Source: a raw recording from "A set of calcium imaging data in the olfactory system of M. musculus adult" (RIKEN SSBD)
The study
In vivo two-photon GCaMP imaging of the adult mouse olfactory system (sensory neuron cell bodies, their axon terminals in glomeruli, and mitral/tufted cell dendrites and cell bodies). The collection was made to compare activity during nasal airflow (natural breathing, artificial sniffing or continuous flow) and during odors at several dilutions.

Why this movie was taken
It is one of repeated trials on this field at airflow rates of 50, 100 and 200 (probably mL/min). It shows mitral/tufted cell dendrites in glomeruli of a living mouse; the GCaMP variant is not recorded. Both panels show the same 509 x 509 um field (1.99 um per pixel). Left: fluorescence in gray, lightly smoothed. Right: dF/F against the 0-9 s mean, 4 um blur; black no change, red +30%, yellow +80%, white +150% or more, blue -25%, cyan -50%. 104 frames, 0.429 s apart, 0.0-44.2 s, 3-frame running mean. Airflow times are not recorded; onset near 13 s is only inferred from other sampled trials, offset is unknown. No motion or bleaching correction; single sniffs are not resolved, and flicker or banding may be aliasing.

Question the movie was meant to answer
Does fluorescence in the glomeruli change when air flows through the nose and, if so, where, when and in which direction?

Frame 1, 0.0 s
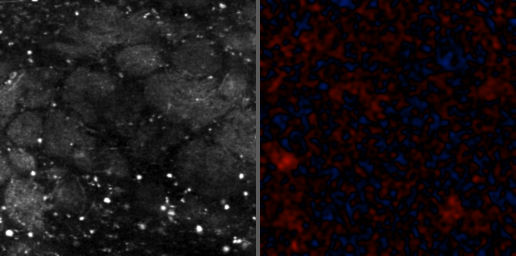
Each rounded domain here is a glomerulus, where the apical dendritic tufts of mitral and tufted cells, carrying GCaMP, receive glutamate from the axons of sensory neurons that share one odorant receptor. The tufts fill these domains with dim, fine-textured fluorescence, and the darker seams between them probably hold unlabelled juxtaglomerular cells, glia and vessels. The bright puncta cannot be identified from this frame.

Calcium enters the tufts through glutamate receptors and voltage-gated channels, so GCaMP reports synaptic drive together with dendritic spiking. Other work shows that many sensory neurons are mechanosensitive, so air alone can excite them. Periglomerular and other local interneurons can in turn inhibit mitral/tufted cells, which are often spontaneously active, so airflow could raise calcium in some glomeruli and lower it in others. The experiment tests for such changes.

For now the network appears to be at rest, before the inferred airflow onset. Most tufts sit close to their own 0–9 s mean, with only weak speckle that is largely noise. One small oval glomerulus is modestly above its mean, and a larger, dim round one is slightly below. These may be spontaneous or breathing-linked fluctuations, but one frame cannot separate them from drift or aliasing.

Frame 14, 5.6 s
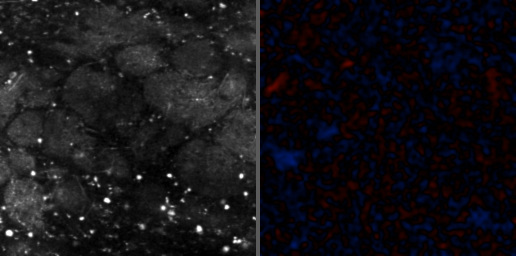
The glomerular network stays at rest, with no tuft holding a lasting rise or fall. The small oval glomerulus that was above its mean at the start is now modestly below it, but this is not a one-way decline: it was already below at 1.7 s and above again at 3.9 s. The fluctuation fills this glomerulus while most neighbours stay near baseline, so it is unlikely to be random pixel noise. Its mitral/tufted dendrites share one receptor channel's input and, as other work shows, are coupled electrically and by glutamate spillover, so they probably rise and fall together in spontaneous or breathing-driven bursts. Slow sampling could alias breathing, so the apparent rhythm is not reliable.

The larger round glomerulus also crossed its mean and is slightly below again, so its earlier dip was not sustained inhibition. A thin process near a neighbouring glomerulus varies too, but slight tissue movement could explain that. Any airflow response must outlast or exceed these fluctuations.

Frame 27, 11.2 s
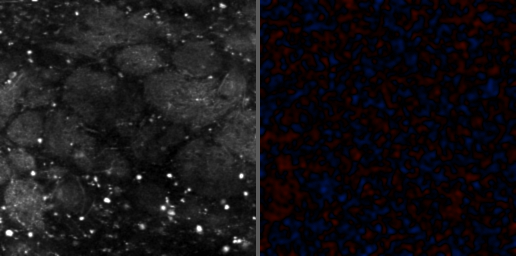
The glomerular network is still at rest just before the inferred airflow onset, with no tuft holding a change. The small oval glomerulus recovers to about its mean by 6.4 s, sinks again from 8.6 to 10.3 s, then ends slightly above it. These further reversals support shared, fluctuating drive to its mitral/tufted dendrites, probably spontaneous or linked to breathing. Falling calcium could reflect less sensory glutamate release or more local inhibition; the movie cannot separate these.

Around 8.6–9.4 s, many upper glomeruli dim faintly together while the thin process swings from above to below its mean, and both largely recover by 11.2 s. A small shift in focus would explain this better than coordinated inhibition. A crescent inside the round glomerulus above the oval one brightens briefly at 8.6 s and fades; it could be part of one dendritic tuft firing, or the same shift. The large granular glomerulus is only faintly raised at 11.2 s, too weak and brief to call a response.

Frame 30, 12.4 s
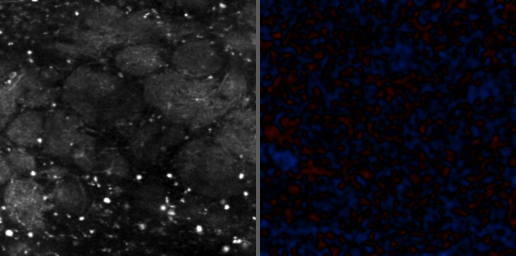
The network still shows no sustained response to airflow, but two neighbouring glomeruli vary on separate schedules. The small oval glomerulus is slightly above its mean through 11.6 s, reaches about baseline at 12.0 s and is clearly below by 12.4 s. The large granular glomerulus beside it stays faintly raised until 12.0 s, then returns to baseline. Because the oval one falls first while its neighbour is still up, a single shift in focus or brightness explains this poorly. Each glomerulus's mitral/tufted dendrites probably follow their own receptor channel's input and local inhibition.

The oval glomerulus's fall repeats its earlier dips, so it does not yet indicate airflow-evoked inhibition, although the inferred onset is close and uncertain. The granular glomerulus's rise lasted longer than the earlier note suggested, but it remained weak and has ended. Faint dimming across some upper and right-hand glomeruli at 12.4 s resembles the earlier widespread dip and may again be slight tissue movement.

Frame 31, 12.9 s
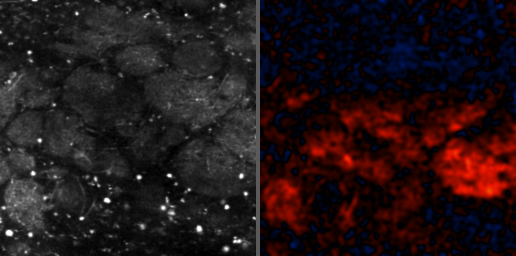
Mitral/tufted dendrites in many glomeruli across the middle and lower field now take up calcium almost together, the first strong response and probably the start of airflow. The large round glomerulus low on the right leads, rising by about 25% up to its border, and the large granular one rises by about 15%. Narrow seams between responders stay near baseline, so synaptic drive to the tufts explains this better than movement or stray light. Air probably excites mechanosensitive sensory neurons, whose glutamate depolarises the tufts; residual odour in the air could contribute.

Drive is uneven: the small oval glomerulus only returns to about its mean, and the dim round one below it stays flat inside while a curved process at its edge brightens. The upper glomeruli remain flat or slightly low, but the straight boundary across the field suggests the line scan passed them before onset, so they cannot yet be called unresponsive. Frame averaging probably understates the rise.

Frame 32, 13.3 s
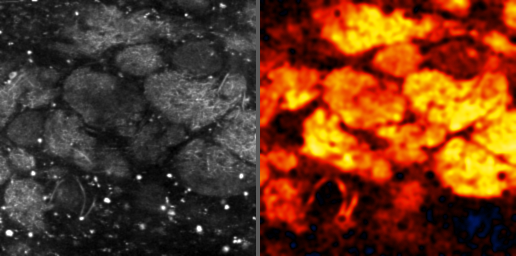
The airflow response now spreads through most of the network, as mitral/tufted tufts in the upper glomeruli, flat one frame ago, load with calcium. This supports the view that the scan passed them before onset, rather than that they were unresponsive. The broad top glomerulus and several central and right-hand ones reach about 65–80% above their mean. Their fine dendritic texture brightens while the seams stay much dimmer, as expected if glutamate from sensory axons depolarises the tufts.

Strength differs by glomerulus. The small oval one now joins at roughly 40%, so its earlier dips did not foreshadow inhibition, while the granular one doubles its rise but only to about 30%. The round glomerulus above the oval stays near baseline, and the upper-right round one rises only about 15%. Their receptor channels may be less airflow-sensitive, or local inhibition may offset excitation. The dim round glomerulus remains flat inside while curved processes on both sides brighten, perhaps dendrites serving other glomeruli. The faint dip at lower right lies in dim tissue and is not yet clear inhibition.

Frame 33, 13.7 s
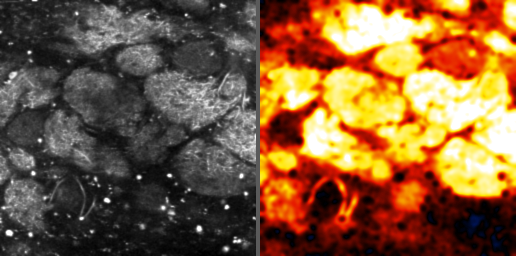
The airflow response is still growing, and calcium roughly doubles its rise in many mitral/tufted tufts. The broad top glomerulus, the large central-right one and its right-edge neighbour now approach or pass 150% above their means, overtaking the low-right glomerulus that appeared to lead. That early lead therefore probably reflects scan order more than faster drive. Because each frame averages three, the steady climb may hide a more abrupt onset, so sniff-by-sniff summation cannot be inferred.

Response strength stays specific to each glomerulus. The small oval one reaches about 85–90%, while the granular one reaches only about 45%. The curved processes beside the dim round glomerulus also keep filling, from about 35% to 55%, so their dendrites have not reached a plateau. The upper-right round glomerulus rises to only about 35% beside a neighbour several times stronger, consistent with separate receptor inputs. The round one above the oval rises by less than 10% and the dim round one stays at baseline inside, through weak input or offsetting inhibition. The faint lower-right dip shrinks, weakening the case for inhibition there.

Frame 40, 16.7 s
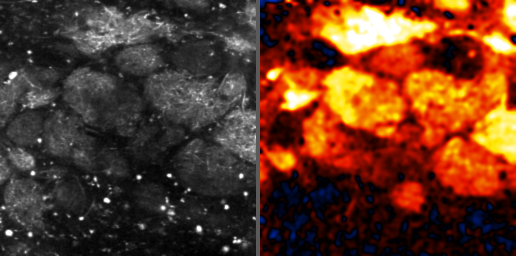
The airflow response peaks at about 14.2–14.6 s, when the broad top glomerulus reaches roughly 200% or more above its mean and even the small oval one reaches about 135%. It then turns into a decline that differs between glomeruli. The broad top glomerulus still holds about 140% at 16.7 s, and the small oval one about 65%. The large central-right tuft falls from above 150% to about 60%, and the small glomerulus below the broad top one drops further, to about 40%. The upper-right round one peaks near 50% and returns to its mean, the granular one fades early to about baseline, and the curved processes nearly lose their signal. Bleaching or indicator decay alone would hardly give such different courses, so sensory adaptation, presynaptic inhibition of the axons and local inhibition probably act unequally.

In the left-hand glomerulus, the lower part stays high while the upper part fades, so it may be two abutting glomeruli. The round glomerulus above the oval peaks at only 10–15% before sinking back.

The dim round glomerulus lies about 2–3% below baseline from roughly 15.5 s. That is hardly more than its swings before airflow, though it sinks further, by 4–8%, in repeat trials at this rate, so weak inhibition or reduced input is plausible.

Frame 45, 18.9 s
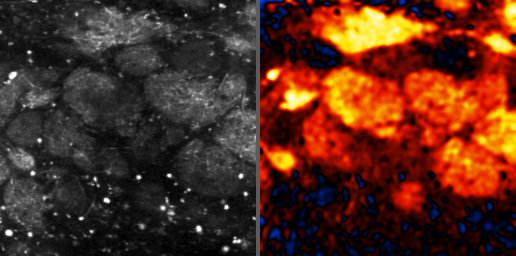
The airflow response keeps declining in most tufts, but small bumps now ride on the decline. The broad top glomerulus falls from about 140% to 100%, its right-edge counterpart from about 100% to 65%, and the small glomerulus below the broad top one from about 40% to 12%. The central-left tuft holds near 80% until 17.6 s before falling to about 55%. The small oval glomerulus climbs from about 65% to 90% at 18.5 s, and the large low-right one from about 40% to 50%. The scan reaches these two later in each frame than the central-left tuft, and their bumps also come later. A fast rhythm of sensory drive shared across the network, sampled too slowly, could therefore look like separate rises. Bleaching cannot produce them, and fresh drive suggests that air is still flowing.

The upper-right round glomerulus, weakly excited at first, now sits at its mean in its core, within 1–2% and inside its own swings before airflow, while its rim and one internal spot stay raised. Its mitral/tufted dendrites have lost their excitation beside strongly active neighbours, through adapted input or local inhibition, but suppression below rest is not established.

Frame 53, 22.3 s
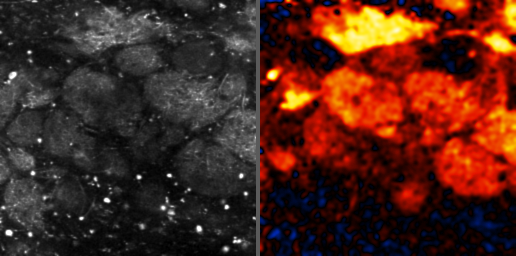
Airflow-driven excitation now rises and falls about every 3 s on top of its decline, and the timing follows the scan. The broad top glomerulus climbs to about 120% at 19.7 s and dips to 85% at 21.5 s. The central-left, large central-right and right-edge tufts crest at 20.2–20.6 s, at about 65–75%, then fall to 40–50%. Lower still, the small oval glomerulus crests at 21.0 s, near 60%, and the low-right one at 21.0–21.5 s, near 40%, after both had dipped around 20.2 s.

A progression down the scan lines, across glomerular borders, is what a faster rhythm shared by the whole network would produce when each line samples it a little later. The delay fits a drive of about 2 Hz, and repeat trials at this rate show the same ordering during the response but not before or after it. Sensory axons are therefore probably releasing glutamate in time with sniff-like pulses of air, so air is still flowing and the apparently opposite movements need not mean separate inputs or inhibition.

Slower differences remain glomerulus-specific: the broad top one still averages about 100%, while the oval ends near 35%. The core of the upper-right round one lies 3–5% below its mean inside a raised rim, about the size of its swings before airflow, so suppression is possible but weak.

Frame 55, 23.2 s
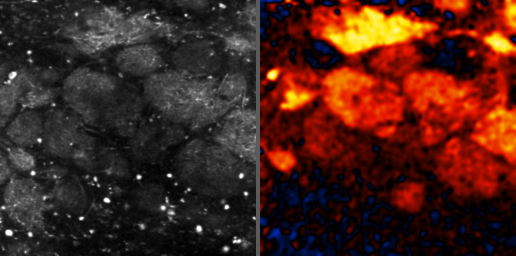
Excitation begins to fall in most responding tufts, with the large low-right glomerulus ahead. Its mitral/tufted tufts slip from about 35–40% to 30% by 22.7 s and then to roughly 20% at 23.2 s. The broad top, central-left and right-edge tufts rise slightly at 22.7 s, to about 105%, 45% and 55%, then also lose roughly a sixth of their signal by 23.2 s. The low-right glomerulus is therefore not losing its drive alone. The scan reaches it later in each frame, so it would show a fall in shared sensory glutamate first, and the rhythm riding on the response would also put it in a low phase while the upper tufts crest. Because each frame averages three, the true drop may be sharper.

The small oval glomerulus instead rises, from about 35% to 45%, although it lies at a similar scan height. Its dendrites may receive longer-lasting input or clear calcium more slowly, so scan timing does not explain everything. The small round glomerulus below the low-right one also holds, near 23%.

The core of the upper-right round one stays about 3% below its mean. Whether airflow has just ended remains unclear.

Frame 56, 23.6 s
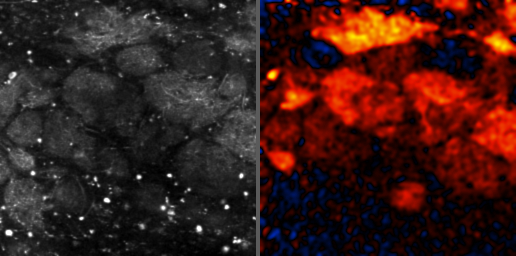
Excitation now falls across most of the responding network at once. The broad top glomerulus drops from about 85% to 55–60%, the central-left tuft from about 40% to 25–30%, the right-edge tuft from near 47% to 33%, and the low-right one from 21% to 13%. The low-right glomerulus's fall at 23.2 s was thus the early edge of this shared decline, as expected from scan order.

Reduced sensory glutamate is probably the shared cause, most simply because airflow has stopped, though a small focus shift could add to it. The decline is not uniform: the small oval glomerulus loses only a little, and a small round one below the low-right glomerulus holds. The round one above the oval, almost silent through the response, edges up to about 14%. In the central-right tuft, a band and a thin curved process below it outlast their surroundings, perhaps dendrites of more strongly driven cells.

The core of the upper-right glomerulus remains only about 3% below its mean, no deeper than before, so its slight dimming does not track the strength of its neighbours.

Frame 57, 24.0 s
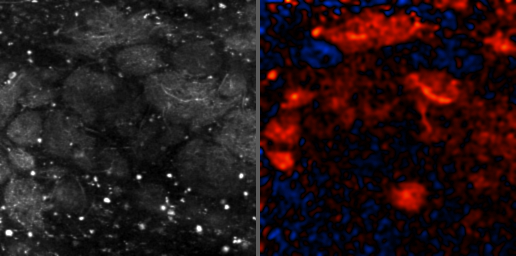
Airflow-evoked excitation is collapsing across the network, and the loss is fast. In about 0.4 s the broad top glomerulus falls from 55–60% to about 20%, the central-left tuft from 25–30% to 7%, and the right-edge tuft from 33% to about 10%. The small glomerulus below the broad top one reaches baseline. Such a steep, shared fall after the slow earlier decline suggests that sensory glutamate release has largely stopped. Repeat trials of this field at the same rate collapse at the same time, about 10 s after their onset, so airflow offset explains this better than a chance low phase of breathing.

A few glomeruli go the other way. The round one above the small oval glomerulus, only weakly responsive at airflow onset, rises to roughly 20%, and the small round one below the low-right glomerulus climbs slightly, to about 28%. Their mitral/tufted dendrites may be escaping inhibition as active neighbours fall quiet, or may receive a separate, later excitation; general dimming would not do this.

In the central-right tuft, a curved band and the thin process below it stay raised while their surroundings fade, suggesting longer-lasting calcium in particular dendrites, although a small focus shift could sharpen them.

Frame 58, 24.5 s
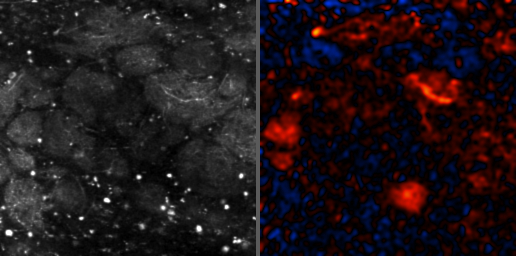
The network keeps returning toward rest, as expected if sensory glutamate release has largely ended and the mitral/tufted tufts are clearing calcium. The broad top glomerulus, the strongest responder, falls from about 20% to 10%, leaving only fine strands and a spot at its tapered end. The small oval one, which held out at 23.6 s, now drops to roughly 15%, and the upper left-hand tuft shrinks to a small focus.

The two late risers do not follow: the round glomerulus above the oval keeps about 20–25%, and the small round one below the low-right glomerulus stays near 30%. Their persistence supports release from inhibition or separate excitatory input, though neither is shown directly.

The curved dendrites in the central-right tuft also persist. The spot at the broad top glomerulus's end brightens beside a patch that stays below baseline; such paired opposite changes in sharp structures could reflect a small tissue shift as well as lingering dendritic calcium.

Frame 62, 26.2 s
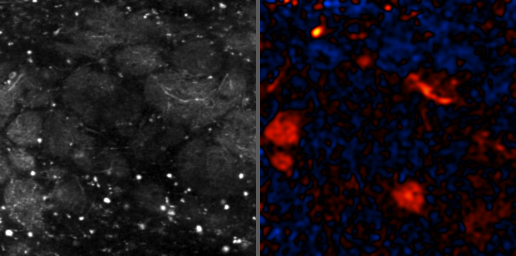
The network has largely finished clearing its airflow-evoked calcium. The broad top glomerulus loses its remaining strands by about 25.7 s, and the large central-right tuft empties around its curved dendrites. Several upper glomeruli now sit slightly below their means, the upper-right round one by about 7%. Sustained inhibition or reduced spontaneous input could cause that, but because the dimming spreads across borders, focus drift or bleaching is also plausible.

Activity continues in a few glomeruli. The small oval one fades to about 10% at 24.9–25.3 s, then climbs back to roughly 20% by 26.2 s, which slow calcium clearance cannot produce. Its mitral/tufted dendrites must be newly excited or less inhibited, perhaps resuming the fluctuations seen before airflow. The round glomerulus above it holds at 20–25% and fills more evenly, while the small one below the low-right glomerulus stays near 27–30%, so both outlast the main response.

The curved dendrites and the spot at the broad top glomerulus persist. The patch beside the spot hardly recovers while the spot brightens further, so a small tissue shift remains possible.

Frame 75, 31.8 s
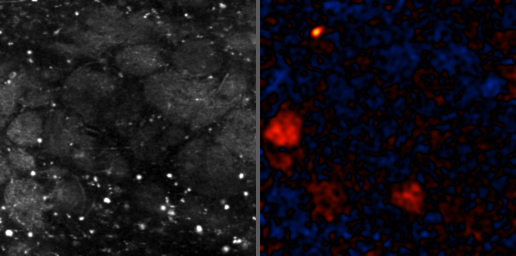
The airflow response is over in most tufts, but a few glomeruli keep their own activity. The round glomerulus above the small oval one climbs from about 23% to 44% by 29.2 s, then returns to about 24%. A renewed rise is not leftover calcium, so its mitral/tufted dendrites are probably receiving fresh input or less inhibition. Because the same glomerulus rises after the main response in repeat trials and at lower flow rates, this looks like a delayed effect of the airflow rather than chance activity. The oval one follows another course: near baseline at 27.0 s, back to roughly 20% at 29.2 s, and down to 10% by 31.8 s, much like its fluctuations before airflow.

The dim round glomerulus, which barely moved during airflow, now sits about 5–7% above its mean, perhaps as a rebound. A dim patch of tissue at lower right also rises by about 10% at 27.9–28.8 s and fades. A small glomerulus at the right end of the large central-right tuft instead falls about 10% below its mean from 27.0 s.

The curved dendrites in that tuft and the thin process at the left edge fade from view together after 29.2 s. This shared timing favours a focus shift over the lasting dendritic calcium suggested earlier.

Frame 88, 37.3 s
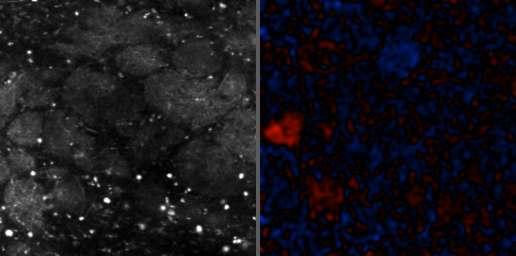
Most of the network stays near rest, while a few glomeruli keep changing on their own schedules. The round glomerulus above the small oval one fades from about 24% to 6–8% by 36.5 s, then climbs back to roughly 14% at 37.3 s. That upturn points to renewed excitation or less inhibition of its mitral/tufted dendrites, not a slow tail of airflow-evoked calcium. The oval one swings around its mean, below it at 33.5 and 35.6 s, much as before airflow. The small round one below the low-right glomerulus loses most of its rise by 34.3 s, so its late excitation is ending.

The curved dendrites in the central-right tuft briefly reappear at 33.5–33.9 s, while the small glomerulus at its right end dims and the thin left-edge process recovers. Such opposite changes in separate sharp structures fit a small focus shift better than dendritic firing.

The small glomerulus below the broad top one stays about 5–8% below its mean as neighbouring tufts return to baseline by 37.3 s. This selectivity makes bleaching or general defocus less likely, and favours local inhibition or reduced tonic input.

The spot at the broad top glomerulus's end falls steeply after 33.5 s and is nearly gone by 37.3 s, through calcium clearance in a small structure or movement out of focus.

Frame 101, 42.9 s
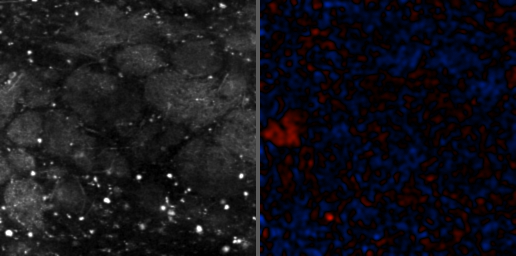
The network remains near rest, with spontaneous-looking activity in a few glomeruli and no second airflow response. The round glomerulus above the small oval one holds about 14–20% through 41.2 s, then fades to roughly 8% and becomes patchy inside, so excitation of its mitral/tufted dendrites is waning. The oval one sits mostly below its mean from 38.2 to 42.1 s, then returns to baseline. Their opposite states fit separate receptor inputs or local inhibition, and the oval's recovery resembles its fluctuations before airflow.

The dim round glomerulus loses its faint elevation by about 39 s. The glomerulus below the broad top one returns to its mean at 40.3–41.2 s but is about 5% below it again by 42.1 s, so its dimming has not ended.

A spot near the broad top glomerulus's tapered end reappears, peaks at 40.3–41.2 s and nearly vanishes by 42.9 s. The thin left-edge process dips during that peak, favouring a small tissue shift over dendritic firing; the brief recovery of the neighbouring glomerulus at the same moment may share that cause.

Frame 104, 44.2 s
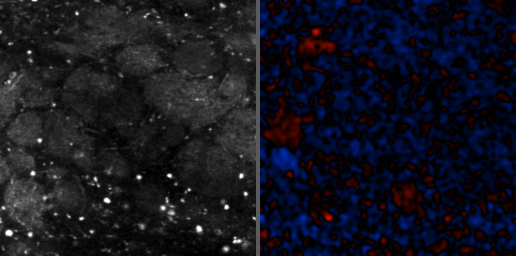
The network ends near rest, with a few glomeruli still changing separately rather than responding together to air. At the tapered end of the broad top glomerulus, a patch of tuft and the nearby spot brighten together from 43.3 s, the patch reaching about 15% by 44.2 s. This suggests local excitation of some mitral/tufted dendrites, but a thin curved edge below also sharpens, so a small axial shift could contribute.

The small round glomerulus below the low-right one regains only about 5%, too little to count as renewed excitation. The small oval one drops clearly below its mean, by about 13% at 44.2 s, while the round one above it stays faintly raised, at about 6%. Such opposite states in neighbours fit separate inputs or local inhibition.

Overall, the movie supports a strong but uneven excitation near the inferred airflow onset, with weaker, less certain suppression. Airflow timing was not logged, but repeat trials of this field rise near 13 s and, at this rate, collapse near 23–24 s as well, so the response is very probably locked to the stimulus.

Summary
Mitral/tufted dendrites in each glomerulus receive glutamate from sensory axons sharing one receptor, while local interneurons can restrain them; GCaMP reports the resulting calcium. From 0 to 12.4 s the network was near rest, apart from small fluctuations, clearest in the small oval glomerulus. At 12.9–13.3 s calcium rose across most glomeruli, peaking at 14.2–14.6 s at 150% or more in the strongest. Air probably excited sensory neurons mechanically, as known from other work [PMC13116878]. The response then declined at different rates: the broad top glomerulus still averaged about 100% near 22 s, while others faded within 3 s. A 3 s ripple rode on it, delayed down the scan lines, as expected if a drive of about 2 Hz, probably sniff-like, was sampled slowly. From 23.2 to 24.5 s most tufts collapsed toward rest, probably because airflow stopped. A few glomeruli stayed active or rose, and continued varying separately to 44.2 s without a second network-wide response.

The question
The movie answers largely. Glomerular fluorescence clearly changes: it rises across most of the field from 12.9 s, strongly by 13.3 s, is still raised in many glomeruli at 22.7 s, and has largely gone by 24.5–26.2 s. Strength and duration differ between neighbours. Decreases are weak: the upper-right round glomerulus lies 3–5% below its mean around 20–22 s and the dim round one 2–3%, no more than about their swings before airflow. One glomerulus rises mainly after the others fall. Onset and offset were not recorded, but other trials of this field rise near 13 s and, at this rate, fall near 23–24 s, which ties the response to the stimulus. Without a no-flow control, residual odour cannot be excluded as part of the cause.

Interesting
1. The round glomerulus above the oval one rises only 10–15% at onset, then climbs from about 23.6 s to 44% at 29.2 s and fades slowly. It also rises late in five other trials, at rates 50, 100 and 200, so an airflow-linked off-response is likely; release from inhibition is only one possible cause. Test: log airflow and block GABA receptors locally.

2. The upper-right round glomerulus is excited to about 50%, then loses this by 16.7 s beside strongly active neighbours. It ends slightly below its mean, but stays there after they fall silent, which is weak support for lateral inhibition. In other work on odour responses, suppressed mitral/tufted calcium was nearly always matched by reduced glutamate input [PMC8059884]. Test: image glutamate and calcium in these tufts together, with a calcium-insensitive reference to correct focus.

3. Between 17 and 23 s, tufts at different scan heights seem to rise and dip in opposition. The delay follows scan position and repeats in other trials, so a shared rhythm near 2 Hz explains most of it, with good confidence; its source, probably pulsed air, was not recorded. Test: scan faster with nasal pressure recorded, and see whether each glomerulus keeps its own sniff phase.

